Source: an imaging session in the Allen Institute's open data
# A moving background suppresses cells that favour a small patch, but deeper V1 registers conflicting motion

A small patch of moving dots on a dark screen excited cells in primary visual cortex (V1) and in two higher visual areas of this mouse. When the rest of the screen filled with moving dots, the cells that favoured the patch lost 80 to 95% of their activity. Making the background move against the patch, which to a human eye makes an object stand out, did little to rescue the typical cell.

The disagreement between patch and background was registered most clearly in V1, which had the best view of the patch. Cells 275 µm below the surface became steadily more active as the two directions diverged, while the population 110 µm above them barely changed. A fourth area largely ignored the screen and followed the animal's brief steps instead.

## The circuit and the experiment

When an animal moves, the whole image slides across its retina. An object that moves on its own shows up as a local exception to that flow. To find it, a circuit must compare motion in one place with motion around it. The simplest tool is surround suppression, in which stimulation outside a cell's receptive field (the part of the scene that excites it) weakens its response. If suppression is strongest when centre and surround agree, the cell detects relative motion. If any surround will do, the cell detects only isolated things.

Mouse V1 feeds a ring of higher areas. The anterolateral (AL), anteromedial (AM) and rostrolateral (RL) areas are usually grouped into a pathway for motion and action. Here all four areas were imaged together in a male mouse, 117 days old, whose excitatory neurons made the calcium indicator GCaMP6f. Each area was sampled about 9.5 times a second at two depths, one near 170 µm and one between 267 and 297 µm. These correspond roughly to the middle of layer 2/3 and to its lower part or the top of layer 4. There were 679 distinct cells: 217 in V1, 131 in AL, 108 in AM and 223 in RL. "Activity" below means firing inferred from the calcium signal.

The mouse was head-fixed on a wheel, and no task or training history is recorded. After receptive-field mapping, drifting gratings and a few minutes of blank screen, it watched about 2,000 dot displays over 51 minutes. Each lasted one second and was followed by half a second of darkness. A display was a central patch roughly 25 to 30° wide, a full screen of dots, or the patch set within a background moving in another direction. The patch stayed in place while its dots moved. Usually all or 60% of the dots shared a direction, and occasionally none did.

Activity depended on which display was shown in 71% of V1 cells, 64% of AL cells and 56% of AM cells, but only 7% of RL cells. Mapped receptive fields lay within 15° of the patch centre for 45 cells in V1, about a dozen in AL and 5 in AM, which limits every comparison between areas.

## A moving background nearly silences the cells that favour the patch

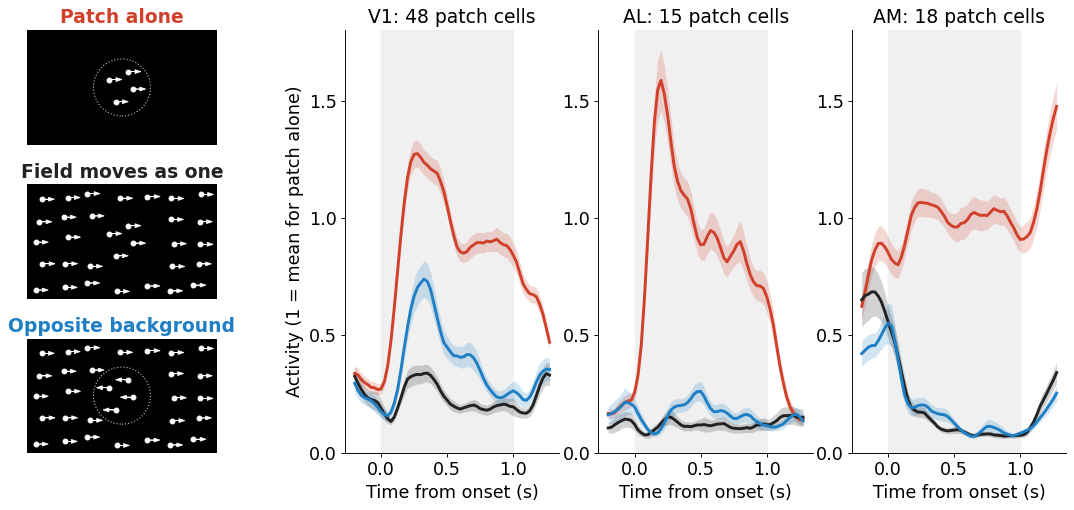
Two opposed groups of cells stood out. "Patch cells" were excited by the lone patch and were at least twice as active for it as for the full screen. They made up 22% of V1, 11% of AL and 17% of AM. "Field cells" had the reverse preference and made up 35 to 38% of each of these areas. Position explained part of the split. In V1, 21 of the 45 cells looking at the patch were patch cells, against 2 of the 24 looking more than 25° away.

The full screen also put moving dots where the patch had been, so the patch cells' weak response to it points to suppression. On trials not used to pick the cells, the median patch cell kept 19% of its activity in V1, 6% in AL and 10% in AM. Across all V1 cells excited by the patch's arrival, the median was higher, about 45%. Suppression was present from the start of the response. In AL the background removed even the initial burst. In AM, where a few patch cells were also active in the dark gaps, the background pushed activity down within about 0.2 seconds.

Reversing the background helped only a little. The median patch cell went from 19 to 24% of its lone-patch activity in V1, from 6 to 12% in AL, and from 9 to 10% in AM. Five V1 cells recovered fully, which lifts the blue curve in the figure, but no AL or AM cell did. Patch cells also cared little about coherence within the patch. Dots moving every which way drove them 88 to 100% as well as dots moving together. Most of these cells therefore report that something small is alone on the screen.

In other work, somatostatin-expressing inhibitory neurons supply surround suppression in mouse V1 (Adesnik and colleagues, 2012). Inhibition that pools over a wide area and over all directions would produce what was seen here. The deeper suppression in AL and AM could come from a second round of such inhibition, or from a firing threshold acting on input that V1 has already weakened. Both are guesses. The full screen also delivered more light than the patch, so some suppression may begin in the retina.

## Deeper V1 cells measure the disagreement between patch and background

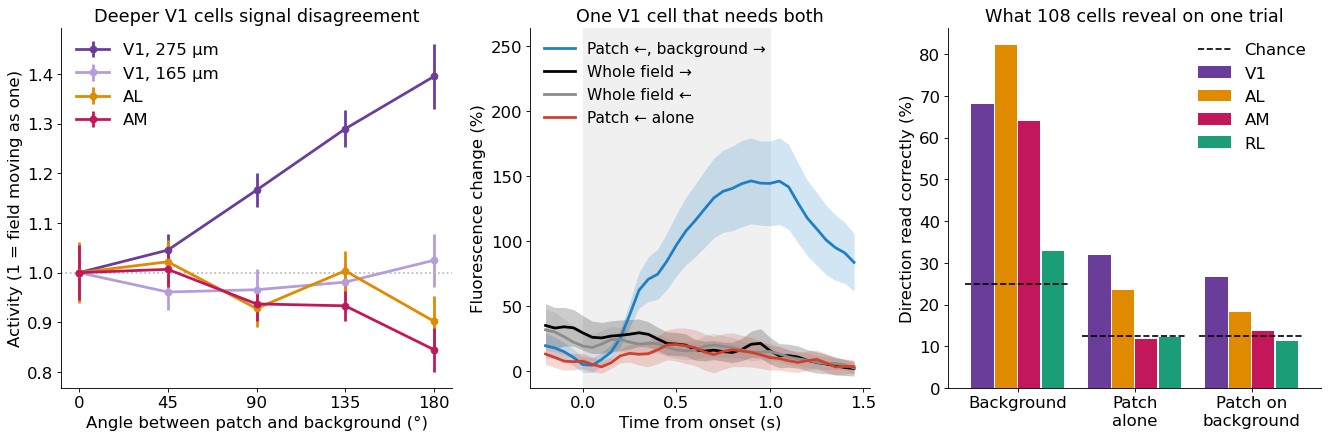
At 275 µm in V1, activity grew with the angle between patch and background (left panel). Compared with a screen moving as one, the 95 cells were 5% more active at 45°, 17% at 90°, 29% at 135° and 40% at 180° (95% confidence interval 24 to 58%). The 122 cells at 165 µm gained only 2% at 180°, although receptive fields at both depths lay about 17° from the patch centre, near its edge.

AM was about 16% less active when the motions were opposed, a borderline effect, and AL as a whole showed no gain. However, the dozen AL cells looking at the patch gained about 30%, though they are too few to be sure.

The deeper V1 cells' gain was 67% when all dots followed their assigned directions and 17% when only 60% did. It appeared by about 0.2 seconds and was largest at 0.4 seconds, a little after the peak of the ordinary response. It held in both halves of the session, in the resting mouse, and for three of the four background directions. Running, pupil size and eye movements did not vary with the angle. A full screen of randomly moving dots also drove these cells about 35% more than uniform motion. They may therefore signal any mixture of directions, whether or not it forms an object.

The signal was a broad, modest bias. Of the deeper cells, 73% leaned towards disagreement. Across V1, 23 cells grew reliably more active with the angle, 15 of them in the deeper plane, and eight grew less active. Two deeper cells were true specialists, responding more than ten times as strongly to an opposed pair as to either motion alone (one is in the middle panel).

The upper layer was not wholly blind to disagreement. Its patch cells gained 29% on average, against 87% for the deeper patch cells. The neuropil, the mesh of axons and dendrites between cell bodies, carried the signal at both depths. That makes stray neuropil light an unlikely cause of the depth difference.

Excitatory cells in the superficial superior colliculus, a midbrain visual centre, are known to increase their responses steadily as the surround turns towards the opposite direction (Barchini and colleagues, 2018). The deeper V1 cells could receive such a signal through the thalamus. They could also build it locally, from inhibition that is strongest for matching directions, or by summing differently tuned inputs from the two sides of the patch's edge. With one imaging plane per depth, a true difference between layers remains a hypothesis.

## Three areas report the background's direction, but V1 best reports the patch's

The background's direction influenced 54% of V1 cells, 56% of AL cells and 42% of AM cells. The direction of a patch set within that background influenced 43 cells in V1, four in AL and none in AM.

On single trials, equal groups of 108 cells revealed which of four ways the background moved 68% of the time in V1, 82% in AL and 64% in AM (right panel above). They revealed which of eight ways the embedded patch moved on 27% of trials in V1, 18% in AL and 14% in AM, where guessing gives 12.5%.

The background did not create this ranking, which may largely reflect coverage of the patch. With the patch alone, the scores were already 32% in V1, 23% in AL and 12% in AM. Yet about a quarter of AM cells became more active when the lone patch appeared. They signalled that it was there without signalling which way its dots moved.

AM also favoured unified motion. A fully coherent screen drove its cells about 50% more than a screen of dots moving in random directions. V1 showed no such gain, and the result in AL was unclear. This agrees with earlier imaging in which AM was the area most sensitive to coherent motion (Sit and Goard, 2020). A plausible mechanism is that AM cells pool direction signals over a region much larger than the patch.

## V1 leads, but cells differ more than areas do

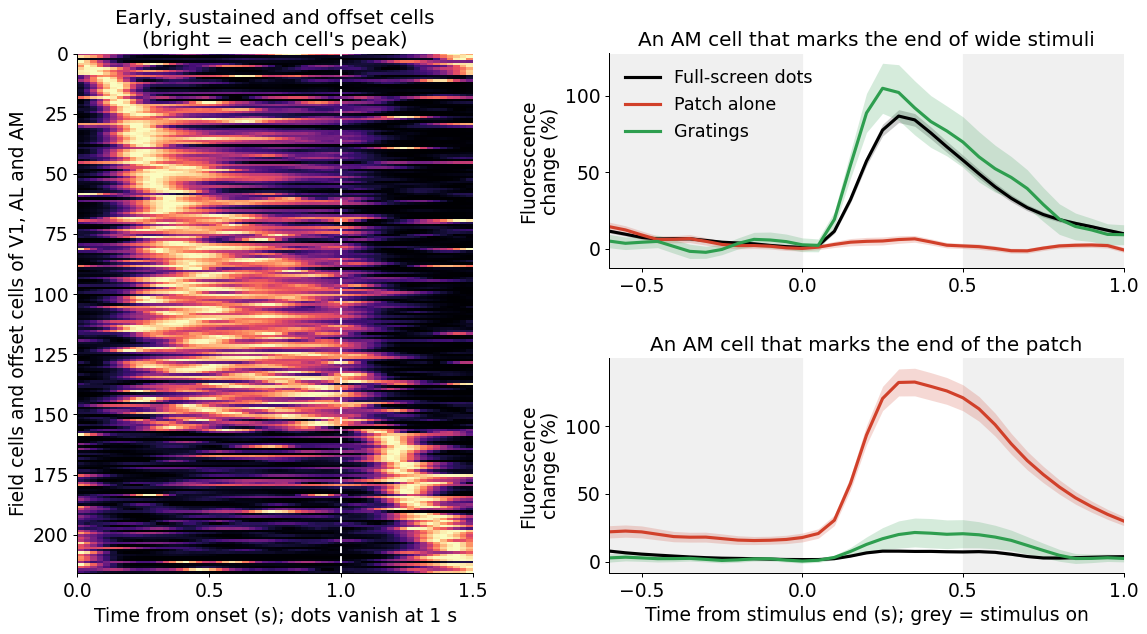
The median field cell reached half its peak 0.18 seconds after the dots appeared in V1, and 0.24 seconds after in both AL and AM. Patch cells followed the same order, at 0.18 seconds in V1, 0.28 in AL and 0.26 in AM. These times include the lag of the calcium signal, so the differences mean more than the absolute values.

The spread within an area was much larger. The middle 80% of AL field cells ranged from 0.11 to 0.48 seconds, so the quickest AL cells were ahead of most of V1. Each cell kept its place, with a rank correlation of 0.82 between separate sets of trials. Of 143 field cells with a clear rise, 41 had faded to less than half by the end of the display, while 44 were more active late than early.

The left panel shows an early wave, a sustained group with loosely defined peaks, and a separate group that waits for the dots to vanish. The average lag fits a relay through V1, while the overlap shows that the areas mostly work at the same time. The slow cells may depend on recurrent excitation, though slow calcium build-up could contribute.

## Some cells fire when the stimulus ends

Eighty-seven cells became more active when full-screen dots disappeared. They made up 23% of AM and about 11% of each other area. Their activity peaked about 0.3 seconds into the gap, at a median of three times its level during prolonged darkness. Under a stricter correction for neuropil about half as many qualified, but AM still had twice the share of V1. Outright suppression below the level in darkness was reliable in only 23 cells, ten of them in AM.

Gratings exposed the same tendency. Summed AM activity just after a grating was 1.9 times that during it, whereas V1 fell to two thirds. A handful of strong cells produced this, and the median AM cell showed no rise. All six AM cells that reliably marked the end of a grating also marked the end of the dots. A grating's end should leave average brightness unchanged, so these cells are unlikely to be simple dimming detectors.

Nor were they just keeping time with the regular rhythm of the displays. One AM cell in the figure fired after wide stimuli and ignored the end of the patch, and another did nearly the reverse, although the timing was identical. Eighty cells marked the end of the patch, and only 32 of them were among the 87. The gap thus carries a brief record of what has just gone. The cause could be rebound from inhibition, or excitation from upstream cells that respond to stimulus endings.

## Most RL cells follow brief steps, while V1 follows any locomotion

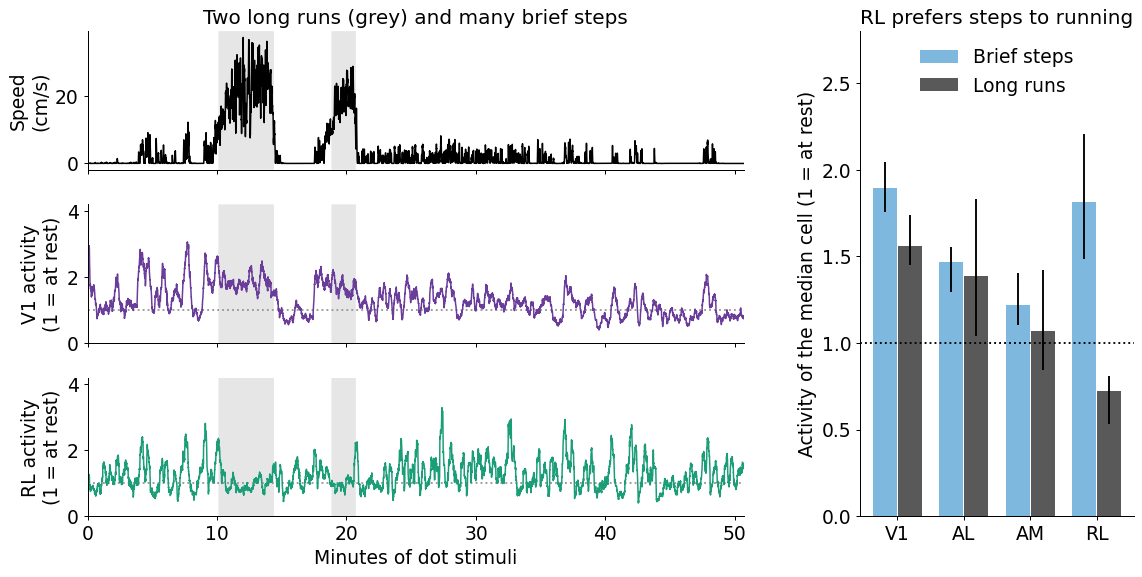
The mouse mostly rested during the dots. It also took many brief steps, averaging 4 cm/s, and made two long runs at about 20 cm/s that together lasted six minutes. The median V1 cell was 1.9 times as active during steps as at rest, and 1.6 times as active during the runs. AL gained less and AM least.

Locomotion is known to weaken surround suppression in V1 (Ayaz and colleagues, 2013), but brief steps did not. They raised V1 patch cells' responses to patch and full screen alike, about 1.7-fold. The long runs could not test this, because for two thirds of that time the eye was turned aside, probably carrying receptive fields off the patch. The median V1 patch cell then gave just 4% of its resting response to the lone patch, while still responding to the full screen.

RL behaved differently. Only ten of its 223 cells had a mappable receptive field, yet 51 became more active as movement began. That is 23% of RL, against 13% of V1. The median RL cell was 1.8 times as active during steps as at rest, but gained nothing from the long runs (0.7 times, or 0.9 compared with rest nearby in time). In all, 82% of RL cells preferred steps to runs. A minority were so active during the runs that RL's summed activity still rose 1.6-fold.

General arousal fits poorly, because the pupil was widest during the runs. Brain movement also fits poorly, because the cells showed almost none of the downward jumps in fluorescence that displacement tends to cause.

RL borders the whisker cortex and is known to combine touch with vision (Olcese and colleagues, 2013). These cells may respond to the whisking or shifts of posture that accompany starting and stopping, neither of which was measured. The imaged region may also have lain at the edge of RL, or viewed space beyond the screen. Its weak visual responses should not be taken as typical of the area.

## Responses weaken over seconds and over the hour, but preferences hold

A lone patch gave the field cells a two-second break from the background in place of the usual half second. After that break, their early response was 26% larger in V1 and AM and 16% larger in AL. Late in the display the advantage had gone. Recovery from synaptic depression could do this. So could the eye, because the pupil was 46% wider after the darker interval and let in more light.

The loss was not specific to direction. Cells responded to their preferred background direction equally well, within about 10%, after that same direction and after its opposite. One second of dots left no sign of a motion after-effect half a second later.

Between the first and last ten minutes, activity during full-screen displays in the resting mouse fell by 25 to 27% in V1, AL and AM. Pupil size did not account for this, and RL did not decline. Habituation is plausible. However, most of V1's fall came around the first long run, activity in the gaps also fell in V1 and AM, and overall fluorescence dimmed by 2 to 7%, so changes in state or in the imaging may contribute. Each cell's preference for patch or field stayed put, correlating at 0.85 to 0.95 between the two halves of the session.

## What this suggests

In this one mouse, a moving background strongly suppressed the cells that favoured a small patch, mostly regardless of direction. A smaller signal for conflicting motion rode on top of this, most clearly in deeper V1. AL and AM carried the background's direction, the presence of an isolated patch and the moment a stimulus ended. One guess is that these areas mainly describe the flow an animal creates by moving, but too few of their cells viewed the patch to exclude a role in finding objects. Centring the patch on their receptive fields, in several mice, would test that idea directly.

